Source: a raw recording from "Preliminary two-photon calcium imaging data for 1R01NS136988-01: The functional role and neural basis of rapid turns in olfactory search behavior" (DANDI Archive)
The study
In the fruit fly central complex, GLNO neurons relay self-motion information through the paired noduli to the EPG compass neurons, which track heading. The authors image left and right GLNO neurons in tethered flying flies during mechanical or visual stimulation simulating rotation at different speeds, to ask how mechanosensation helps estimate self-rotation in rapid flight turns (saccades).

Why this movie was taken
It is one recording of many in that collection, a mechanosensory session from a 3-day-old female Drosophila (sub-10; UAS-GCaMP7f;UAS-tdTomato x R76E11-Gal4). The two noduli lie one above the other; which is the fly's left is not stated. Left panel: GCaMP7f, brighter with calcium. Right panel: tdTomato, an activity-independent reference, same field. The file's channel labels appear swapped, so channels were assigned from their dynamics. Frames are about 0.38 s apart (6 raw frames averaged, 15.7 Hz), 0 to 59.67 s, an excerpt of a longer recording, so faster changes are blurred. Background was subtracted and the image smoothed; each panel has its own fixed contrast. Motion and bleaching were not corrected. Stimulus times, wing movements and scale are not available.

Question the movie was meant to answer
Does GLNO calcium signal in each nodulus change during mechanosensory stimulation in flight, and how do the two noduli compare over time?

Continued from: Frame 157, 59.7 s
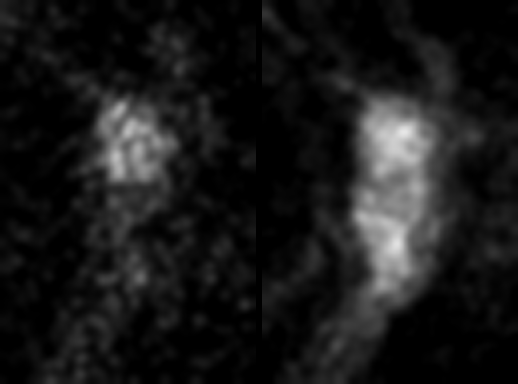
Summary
GLNO neurons are known from other work to collect input in the lateral accessory lobe and gall and deliver it to the nodulus of the same side (PMC6283239), where they contact PEN neurons (PMC9477501) that shift the EPG heading bump. A left-right difference in GLNO activity could therefore report turning.

Here calcium moved repeatedly between the two arbors. The lower nodulus led at 0 s, the upper by 2.3 s; both jumped at 6.1 s, and the lower peaked at 6.5 s as the upper fell. The lower side fired again at 8.4 to 8.8 s, the upper at 11.5 to 13.4 s, and the lower at 16.1 to 18.4 s. The upper fired from 20.7 s, the lower led weakly at 23.7 s, and upper bursts recurred at 26.4, 29.1 and 31.4 s, followed by two lower bursts (33.3 and 37.1 s). The sides then alternated at 40.5, 42.1 and 45.5 s. The upper mostly led from 49.0 to 54.7 s, apart from a brief lower lead at 50.9 s; the lower fired at 56.2 s and the upper peaked at 58.9 s.

Bursts often began within one 0.38 s interval and usually faded over one to two seconds. tdTomato changed little, so the large swaps reflect calcium, although focus probably altered some contrasts.

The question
The movie answers this partly. Calcium clearly changed in both noduli, mostly in opposition: the two levels correlate negatively (rank correlation about -0.6), and their difference is the largest pattern in the movie, about half the variance, against a fifth for their shared changes. In 30 of the 34 frames with the upper arbor strongly active, the lower was at or near its quiet level, below the level both hold when balanced. The relation is not a strict seesaw: both rose at 6.1 s, overlapped at 51.3 s, and were quiet together at 47.4 s. Four other recordings, one with visual motion instead, show similar opposition, so it does not itself identify mechanosensation. Whether mechanical stimulation caused any change cannot be answered without stimulus times and wing movements. Which nodulus is the fly's left is also unknown.

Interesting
First, opposition is strong but conditional. The quiet arbor sinks below its balanced level during its partner's bursts and often recovers as they end (9.9, 38.6, 57.8 s), yet shared rises occur too. Confidence is high for the pattern, low for reciprocal inhibition as its cause. Silencing one side while imaging the other would test it.

Second, bursts tend to start when the brain itself shifts abruptly. In seven of nine sudden shifts (including 6.1, 8.4, 26.4 and 58.5 s) one or both arbors rose in that frame or the next, more than expected by chance, and on either side. A jolt or the fly's own vigorous turn could cause both. Confidence is moderate for the association, low for its cause. Wingbeat and stimulus records would tell.

Third, falls differ in speed: above its quiet level, the upper arbor lost half its signal in under 0.4 s at 32.5 s as its partner fired, whereas the lower took about 1.1 s after 33.3 s. Slow endings may reflect lingering input, and fast ones active suppression. Confidence is moderate for the difference, low for the cause. Patch recording during brief, timed stimuli would tell.

